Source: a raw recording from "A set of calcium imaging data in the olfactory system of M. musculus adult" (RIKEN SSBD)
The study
In vivo two-photon GCaMP imaging of sensory neuron cell bodies, their axon terminals in glomeruli, and mitral/tufted cells, comparing activity during nasal airflow (natural breathing, artificial sniffing or continuous flow) and during odors at several dilutions.

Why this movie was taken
It is one of several strip recordings labelled "on running wheel", scanned fast enough to follow single sniffs. It films olfactory bulb mitral/tufted cells (dendrites in glomeruli, inferred) with GCaMP6f (Thy1 line). Awake natural breathing is inferred, although the archive title says artificial sniffing. No odor is listed; sniff times are unknown. Both panels show the same 509 x 24 µm strip (0.66 µm per displayed pixel, apparently, after 3x enlargement). Top: fluorescence, gray, lightly smoothed. Bottom: dF/F against the whole-movie mean, 5 µm blur: black no change, red +30%, yellow +80%, white +150% or more, blue -25%, cyan -50%. 424 frames, 0.035 s apart, 60.0 to 75.0 s of a 480 s recording. Detector offset is not subtracted, and motion and bleaching are uncorrected, so movement or focus shifts can mimic signals. The mean is not a resting baseline.

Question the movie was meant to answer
Does mitral/tufted calcium change over time without a listed odor, and if so, where along the strip and with what timing?

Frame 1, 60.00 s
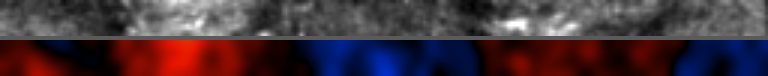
The strip probably crosses several olfactory bulb glomeruli, where mitral and tufted cells spread their apical dendritic tufts to receive glutamate from sensory axons. Each glomerulus collects axons from sensory neurons expressing one odorant receptor, so neighbouring tufts can carry different signals. In other work, nasal airflow alone excites some sensory neurons, partly through their mechanical sensitivity, and breathing paces mitral/tufted activity even without odor [PMC7378796]. Local inhibition from periglomerular and granule cells shapes the phase. GCaMP6f reports the calcium that enters these dendrites through voltage-gated channels and NMDA receptors. It rises within tens of milliseconds; in visual cortex of one Thy1-GCaMP6f line it falls by half in about 140 ms [PMC4177405], so fast sniffs may fuse only partly. The recording asks whether this activity fluctuates without a listed odor, and whether glomeruli do so together.

At this moment calcium appears uneven across the tufts. One bright domain roughly 80 µm wide, a plausible single glomerulus, averages about 20% above its movie mean and about 30% in its core, and a second bright region is weakly raised. The dimmer neuropil between them, and the tissue at the far end beyond the second region, lie modestly below theirs. This opposition argues against a uniform brightness change, but one frame cannot separate sniff-driven activity from slower network state or tissue movement, and below-mean calcium does not by itself show inhibition.

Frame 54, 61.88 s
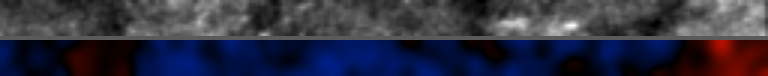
Mitral/tufted calcium rises and falls on two time scales within these two seconds, so without a listed odor the tufts do not hold the pattern seen at the start. Slow swings carry most of the strip above its mean together at about 60.3 s and again near 61.5 s, then below it by 61.88 s. On top rides a small ripple, clearest in the first domain, which dips about every 0.2 s, often together with its neighbours. In other work awake mice sniff at 2-12 Hz and odor-free mitral/tufted calcium follows the sniff cycle [PMC7378796], so the ripple is a plausible sniff signal, with brain state or breath size perhaps setting the slow swings. No airflow trace confirms this, and movement of the running animal could also be rhythmic.

Local differences ride on the shared swings. The middle tissue, about 115 µm wide, dips most deeply at 60.6 s and reaches about 20% above its mean by 61.45 s, so what I called neuropil between domains is probably a glomerular domain of its own. The far end peaks earlier, at 61.31 s, is back at its mean while the others crest at 61.56 s, and stays raised at 61.88 s when almost everything else is low. Distinct sensory input could explain that. Bright landmarks stay in place, arguing against large sideways motion, but focus shifts remain possible.

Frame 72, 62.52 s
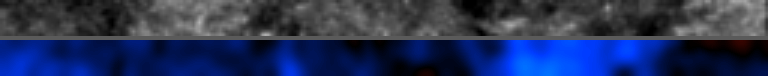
Calcium in the second bright domain, probably one glomerulus's mitral/tufted tufts, runs down in small steps. It is close to its movie mean at 61.99 s, about 15% lower by 62.30 s and 25-30% below by 62.52 s. The drop spans roughly 100 µm and stops near the border with the far end, while its bright structures dim in place. A progressive fall over half a second fits calcium extrusion and buffering after excitatory drive weakens. Local inhibition could contribute, but a slow focus drift could dim this patch too.

The first domain meanwhile stays near its mean and only ripples, dipping at 62.06, 62.30 and 62.52 s, so the two bright domains can part company. The far end swings more widely, about 17% above its mean at 62.20 s and 12% at 62.45 s, with lows at 62.34 and 62.55 s. Its largest loss is about a fifth of its signal in 0.1 s, brisk but not beyond a fast GCaMP6f transient, so these swings need not be movement and could be breathing-paced input shared with the first domain. Most other tissue stays below its mean.

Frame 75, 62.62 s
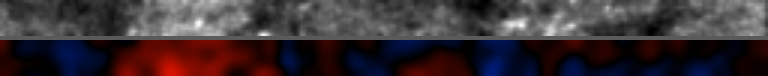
Excitatory drive probably returns to several glomeruli together, and mitral/tufted calcium climbs within about 0.1 s. The first bright domain goes from slightly below its mean to about 12% above it on average and 20% in its core, starting at 62.59 s and filling its width by 62.62 s. The second domain gains even more, from 25-30% below its mean to about its mean, as its bright structures brighten in place.

This recovery is much faster than the half-second rundown before it. That asymmetry fits GCaMP6f, with quick calcium entry through voltage-gated channels and NMDA receptors followed by slower clearance, and makes slow focus drift a weaker explanation for the rundown. It comes about 0.2 s after the previous small upstroke, as expected if a new inhalation supplied the drive, though no sniff time confirms it.

The far end and the middle tissue change by 10% or less. A change common to the whole strip is therefore unlikely, but uneven movement through focus could still contribute.

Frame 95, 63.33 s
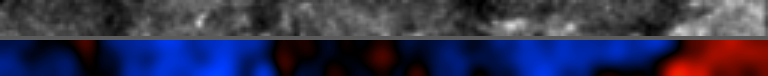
Calcium entry shifts from one group of mitral/tufted tufts to another, so the probable glomeruli are active at different times. The first domain crests at 62.62 s and again at about 62.77 s, roughly 15% above its mean, with a brief dip between. It then steps down through further small crests to about 22% below at 63.33 s. Loss over several hundred milliseconds fits calcium clearance and GCaMP6f decay as successive bouts of drive weaken.

The far end does the reverse. It sinks about 20% below its mean by 62.91 s, then jumps from 14% below to about 20% above between 63.12 and 63.19 s. It stays raised, slightly weaker, at 63.33 s while the second domain beside it falls. The active patch ends near the dark border between them, as expected for a separate glomerulus with its own receptor input.

This supports distinct input to the far end, although gaining a third of its signal in 0.07 s is so abrupt that a local focus shift may add to it. The middle tissue rises only briefly, by less than 10%, at 63.2 s. Without sniff times, phase differences cannot be separated from independent fluctuations.

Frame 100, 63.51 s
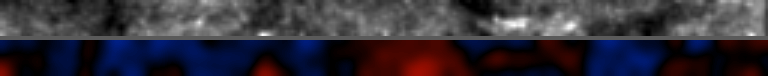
Excitatory drive probably returns to several glomeruli at once after a shared low. Calcium sinks almost everywhere until 63.40 s, with the first domain about 29%, the second about 22% and the middle tissue about 12% below their means. All three then turn around in the same frame, and within 0.1 s the first and second domains and the middle's half nearer the second each gain about 22%. A common inhalation could supply such a step.

The middle stands out, reaching about 10% above its mean in that half, mainly because its low was shallower, not because its tufts lead. The second domain's bright structures brighten in place to about their mean, while its side toward the far end stays slightly low. The first domain climbs back only to slightly below its mean, having started lowest.

The far end is opposed to all of this. It loses its elevation between 63.33 and 63.40 s, about 13% of its signal, and stays near its mean while the others rebound. GCaMP6f decay allows that fall, although its texture changes and focus may contribute.

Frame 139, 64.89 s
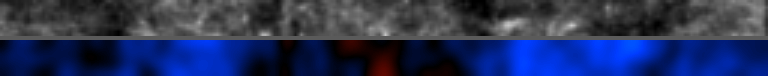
Mitral/tufted tufts in different probable glomeruli take turns being active, then calcium runs down almost everywhere. The middle tissue's rise spreads across most of its width by 63.76 s and is back near its mean at 63.97 s. By then the tissue at the end beside the first domain is raised alone, by nearly 20%. The first and second domains join it from 64.18 s, and the middle peaks again, about 20% above its mean overall and 25% in its half nearer the second domain, at about 64.4 s. It keeps a second crest near 64.55 s, when its neighbours have already returned to their means. Its patch, about 100 µm wide with sharp edges, strengthens the case for a separate glomerulus.

The second domain falls from about 10% above its mean to 26% below it over 0.5 s, a pace that fits calcium clearance and GCaMP6f decay as excitation wanes. The middle is then still near its mean, probably because its drive lasted longer. The near-strip-wide low at 64.89 s could mark weak shared drive, but without sniff times that is a guess, and a focus shift could deepen it.

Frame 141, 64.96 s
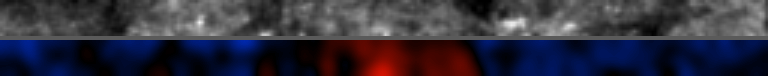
Excitatory drive probably returns across much of the strip, lifting mitral/tufted calcium from the shared low within about 0.07 s. The second domain gains most, from about 26% below its mean to 7% below, and the first goes from 18% to 4% below, while their bright structures brighten in place. The middle tissue gains only about 8%, but it began near its mean, so it now stands above it, by about 10% in its half nearer the second domain. That raised patch stops sharply at the dark border with the second domain, as expected if these tufts belong to one glomerulus.

The middle therefore stands out because it started higher, probably with calcium left from its 64.4-64.55 s activity, rather than because it receives the strongest new drive. The far end gains about 9% and the opposite end hardly changes, so the increase is not uniform.

Rapid calcium entry with a new inhalation would fit, but a return to focus could also brighten several domains together.

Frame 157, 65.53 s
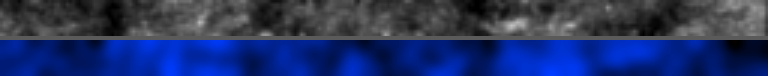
Mitral/tufted tufts along nearly the whole strip go through one shared calcium rise and fall, built of two quick crests about 0.15 s apart. At the first, 65.14 s, the first and second domains go from below their means to roughly 10-15% above while both ends barely move. At the second, 65.25-65.32 s, the second domain and middle tissue peak at 15-20% and the two ends join, the far end jumping from 7% to 22% in one frame. The first domain gains nothing more. The far end is still raised at 65.43 s and remains nearest its mean at 65.53 s, when almost everything else is 10-25% low. Two closely spaced inhalations, the second recruiting more glomeruli, would fit, but no sniff time confirms it.

The 64.96 s rise did not end the low: the middle fell back by 65.07 s, before this broader recovery.

The second domain loses about 35% of its signal in 0.3 s while its bright structures dim in place. GCaMP6f decay after drive stops could contribute, but so large and widespread a drop may also include movement through focus.

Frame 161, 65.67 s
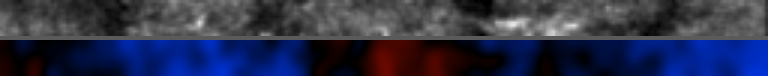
Excitatory drive probably returns to several glomeruli within the same 0.07 s, each gaining a similar amount of calcium. From 65.57 to 65.64 s the middle tissue, the second domain, the first domain and the opposite end all climb by about 13-16%. The middle and second turn first, and the first domain follows by about one frame. The middle alone ends slightly above its mean, with small patches at 10% or more, because its low was only about 12% deep against 20-26% in its bright neighbours. It therefore need not receive stronger input; its tufts may simply have lost less calcium, or rest closer to their mean.

The second domain returns to about 5% below its mean, the opposite end to about its mean, and the first domain stays clearly low, about 15% below. The far end, last to hold its signal, sinks steadily to about 18% below its mean, consistent with later drive and GCaMP6f decay. These opposite changes argue against uniform brightening. Within the middle, the half beside the first domain slips back within one frame, a change small enough to be noise or movement.

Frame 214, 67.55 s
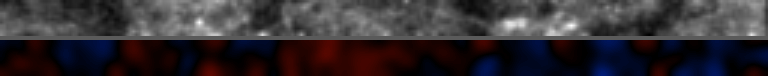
The middle tissue's mitral/tufted tufts produce their strongest calcium rise so far, almost alone. They go from near their mean at 67.27 s to about 25% above it at 67.38 s across roughly 100 µm, while both bright domains and the two ends stay within 5% of theirs. The signal falls by half in about 0.1 s and is only weakly raised by 67.55 s. A brief burst of receptor-specific input to one glomerulus, with fast calcium entry and clearance, fits well. A strip-wide focus shift does not.

Before this the strip sits low, and calcium ripples instead of fading smoothly. From 65.7 to 66.6 s the first domain repeatedly dips to 20-25% below its mean and rebounds to near it, several times about 0.2 s apart, with smaller dips elsewhere. Such pacing is in the range of awake sniffing in other work [PMC7378796]. By 66.60 s nearly every region is roughly 10-20% below its mean. The first and second domains and the opposite end then return to near or slightly above theirs from 66.7 s, with the middle unremarkable until its own event, so it does not follow them at any fixed delay.

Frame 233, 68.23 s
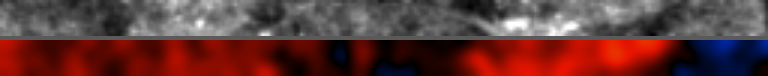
Mitral/tufted tufts of the second domain receive growing excitatory drive in three quick steps after a shallow shared low at 67.66 s. Their calcium crests at roughly 9% above its mean near 67.9 s, 12% at 68.07 s and 24% at 68.23 s, with small dips between. The crests are about 0.15-0.18 s apart, a pace that suggests successive fast inhalations whose calcium partly sums, though airflow was not recorded. The first domain and opposite end join at the later two crests, the first going from about 10% below its mean at 68.01 s to 10% above by 68.09 s and 14% by 68.23 s.

The middle tissue dips about 11% at 68.01 s and returns only to slightly above its mean, and the far end stays below its own, so this is not uniform brightening. The second domain's side toward the far end, slightly low at 63.51 s, now peaks as high as the rest and at the same moment, which weakens my idea of two glomeruli there. A thin process at the border with the middle becomes clearer from 68.01 s, so slight movement, perhaps in depth, may add to the rise locally.

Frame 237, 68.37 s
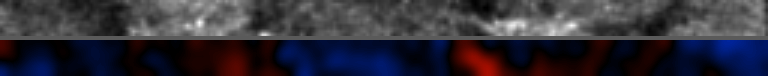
Excitatory drive to the mitral/tufted tufts probably stops after the stepwise bout, and calcium runs down across most of the strip within 0.14 s. The second domain falls frame by frame from about 24% above its mean to its mean, while its bright structures dim in place. The first domain declines from 14% to slightly above its mean, and the opposite end from 13% to slightly below. Measured against the roughly 30% lows seen earlier, the second domain has lost somewhat under half its range, a pace GCaMP6f decay could produce if input ended abruptly.

The middle tissue, which barely joined the rise, goes only from slightly above to about 5% below its mean, a change no larger than its usual ripple. The far end was already low and hardly changes. So the fall is large where the rise was large, as expected for clearance of calcium from that bout.

Only the thin process at the middle-second domain border stays clearly raised. Its own calcium could persist, but because it lies on a sharp bright-dark edge, slight tissue displacement is at least as likely.

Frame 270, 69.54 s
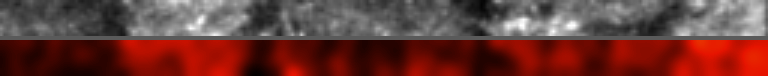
Mitral/tufted tufts at the far end are driven on a different schedule from the rest of the strip, probably by distinct receptor input. Their calcium climbs from about 7% below its mean to 28% above at 68.51 s, dips, and peaks again at 32% at 68.72 s, while the other domains sink to 5-14% below theirs in between and afterwards. The far end then declines to about 12% below its mean by 69.11 s as the others recover. That fall takes about 0.4 s, comfortably within GCaMP6f decay.

From 69.26 s it jumps to about 35% above its mean in 0.07 s. This time the first domain steps up with it, from 3% to 15% in one frame, and the second and opposite end rise less, so the opposition is not fixed. A common inhalation could give that shared step, while the much larger far-end jump needs stronger local input or some movement through focus.

The shared elevation then holds with small crests until 69.54 s, when the first domain is about 19% up, the second 14% and the middle only 10%. Several fast sniffs summing in GCaMP6f, or rising arousal, could sustain it; neither is measured here.

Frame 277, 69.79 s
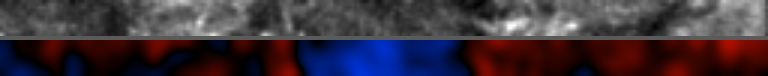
The middle tissue's mitral/tufted tufts lose most in a general rundown, ending their part in the shared rise. They hold a weak share, about 10-12% above their mean through 69.61 s, are back at it by 69.68 s and reach about 12% below at 69.79 s. The middle's two halves fall together across roughly 90-100 µm, with sharp edges on both sides, again as expected for one glomerulus.

The first domain runs down from 19% to near its mean and the far end from 27% to about 9% above, losses nearly as large, while the second domain slips only from 14% to 6%. All could be GCaMP6f decay after drive weakens. What sets the middle apart is that it passes well below its mean, so its drive probably stopped sooner or more completely; periglomerular inhibition is one possible reason. Losing about a fifth of its signal in 0.18 s is within the reach of GCaMP6f decay.

Sharp borders and unequal losses make a strip-wide focus shift unlikely, though local movement is not excluded. The middle's weak share and early loss also mean a fixed delay behind its neighbours cannot explain its timing.

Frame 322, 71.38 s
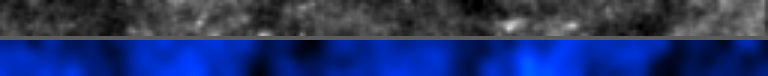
Excitatory drive engages different sets of mitral/tufted tufts in succession, then weakens across the strip. The middle tissue first sinks to about 18% below its mean at 69.86 s. The far end is raised nearly alone, by about 20%, from 69.96 to 70.2 s. Then, between 70.18 and 70.35 s, the first domain climbs from 8% below to 19% above its mean and the second from 9% below to about 12% above. The second thus clearly shares this bout with the first. The middle lags, still low at 70.25 s and peaking at about 12% at 70.50 s, while the first is still 15% up and the far end about 17-20%. Separate inputs reaching the middle one or more sniffs later could explain the delay.

From 70.6 to 71.2 s calcium ripples about every 0.2 s, with dips common to most domains, while the far end stays slightly raised. The strip then runs down, and by 71.38 s the first and second domains are about 24% low, the middle 16% and the far end only 8%. Bright structures dim in place, consistent with weak shared input and GCaMP6f decay, but this widespread drop could include a focus shift.

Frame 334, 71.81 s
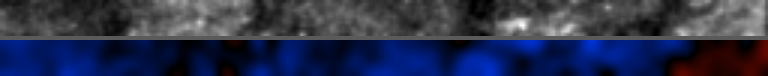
Excitatory drive probably stays weak until about 71.52 s, then returns to the mitral/tufted tufts unevenly. The shared low first deepens, reaching roughly 33% below the mean in the first and second domains, 27% in the middle tissue and opposite end, and 18% at the far end, the deepest low so far. The middle then recovers to near its mean by 71.63 s and the first domain comes back only partway, while the second domain remains about 30% low until 71.74 s. That lag shows the first and second domains can separate, and argues against one uniform focus shift.

A sharper step comes between 71.74 and 71.81 s. The first and second domains each gain about 20%, the first returning to near its mean and the second to about 11% below, its bright structures brightening in place. The far end goes from about 12% below its mean to slightly above it, starting sharply at its border with the second domain. The middle, already recovered, hardly changes. The two steps are about 0.2 s apart, so successive inhalations engaging different glomeruli could do this, but movement through focus may contribute.

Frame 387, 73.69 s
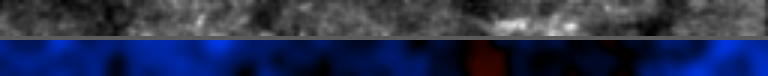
The middle tissue's mitral/tufted tufts probably receive bouts of excitatory drive that their neighbours only partly share. Calcium first returns from the low across most of the strip, and at 72.13 s the first, middle and second domains are 5-11% above their means while the far end slips slightly below. The middle then dips about 5% below, holds a broad elevation of up to 12% from 72.66 to 73.05 s, falls to 9% below at 73.26 s, and peaks briefly at about 9% near 73.40 s. The first domain is near or below its mean during both later rises, so the middle is not simply following it. The opposite end crests at 72.30 and 72.98 s and the second domain at 72.48 s, so no order is fixed.

Beneath these bouts the first domain dips about every 0.2 s, as at 73.09, 73.26 and 73.51 s, and the middle and opposite end fall with some of these dips. A shared sniff-like pace, with glomeruli responding in different strength to each cycle, would fit.

By 73.69 s the first domain, both ends and, slightly, the middle are low, but the second domain stays near its mean, so a uniform focus shift is unlikely. The small raised patch at its dark border with the middle could be displacement.

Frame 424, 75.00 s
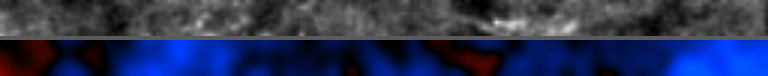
Mitral/tufted calcium stays modest, with brief crests that the glomeruli share unequally, then falls almost everywhere. The first domain dips about 14% below its mean at 74.04 s, crests at 5% near 74.11 s and 8% at 74.29 s, while the middle tissue is still low at the first of these crests and joins, at about 5%, only at the second. Through different receptor input or inhibition, glomeruli sharing drive thus appear to respond to some cycles and not others.

Calcium drops 10-20% below its mean in most domains by 74.57-74.61 s. The far end sinks furthest, to about 31% low at 74.79 s, at a pace GCaMP6f decay allows, and stays there. Near 74.9 s the second domain, the middle and the opposite end crest briefly above or near their means while the first domain only partly recovers, and by 75.00 s only part of the opposite end is clearly raised and the first domain is again 21% low.

The raised patch at the middle-second domain border returns during this low, as the second domain's bright edge extends into the dark gap. That strengthens displacement as its cause, and means some shared lows may include movement. The unequal changes still favour calcium fluctuating without a listed odor, partly together and partly glomerulus by glomerulus, at a pace suggestive of sniffing that no airflow record confirms.

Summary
Mitral and tufted cells spread dendritic tufts in glomeruli, where sensory axons excite them and local interneurons shape their firing. GCaMP6f reports the resulting calcium. Over 15 s, with no odor listed, calcium fluctuated on two time scales. A small, fast ripple at about 5.5 Hz ran through the first, middle and second domains and the opposite end nearly in step, and more weakly through the far end. On it rode slower swings of roughly 20-35% either side of the mean in sharply bordered patches, probably single glomeruli. Some were widely shared: lows at 63.40, 64.89, 65.53, 66.60 and, deepest, 71.52 s, a two-crest bout at 65.14-65.32 s and a broad elevation at 69.3-69.6 s. Others were local: the middle tissue rose almost alone at 67.38 s, the far end at 63.2, 68.5-68.7 and 70.0 s, and the second domain ran down alone to 62.52 s. Inhalation-linked input, brain state and inhibition could all contribute, but none was measured, and movement through focus may exaggerate some changes.

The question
Yes: the calcium signal changes over time without a listed odor, both along the whole strip and by domain. The first and second domains and the opposite end vary closely together (correlations 0.74-0.84), the middle is half-independent (about 0.5) and the far end most independent (0.2-0.4). In timing, the ripple repeats about every 0.18 s. On average the second domain leads the first by about 10 ms, the middle and opposite end trail it by under 10 ms and the far end by about 20 ms; the slower events keep no fixed order. Rises are steeper than falls, as calcium entry and clearance would give. Awake mice sniff at 2-12 Hz, and odor-free mitral/tufted calcium locks to the sniff [PMC7378796], so the ripple is probably breathing-paced. It is not proven: airflow is missing, and steps of head-fixed running mice fall in a similar range [PMC7046600]. The ripple has no matching rhythm in sideways tissue shift, which stays near 1 µm or less, but movement in depth cannot be excluded.

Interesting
1. The roughly 5.5 Hz ripple is shared by separate glomeruli with small offsets. I am confident it is a real rhythm in the signal, moderately confident it follows sniffing. Recorded airflow, wheel speed and nostril occlusion would separate sniffs from strides.

2. The middle tissue and far end act largely on their own, clearest at 67.38 s and at 68.5-68.7 s, while the first and second domains usually pair, parting at 62.52 and 71.67 s. I am confident of the independence, unsure of its cause: receptor input, phase preference or lateral inhibition. The second domain's two sides move together (correlation 0.94), which suggests one glomerulus. Odor mapping, a structural volume and local inhibitory block would test this.

3. The slower shared lows could reflect weaker breaths, running or arousal. Confidence is low because focus may shift. A calcium-insensitive label imaged alongside airflow, wheel speed and pupil size would separate these.

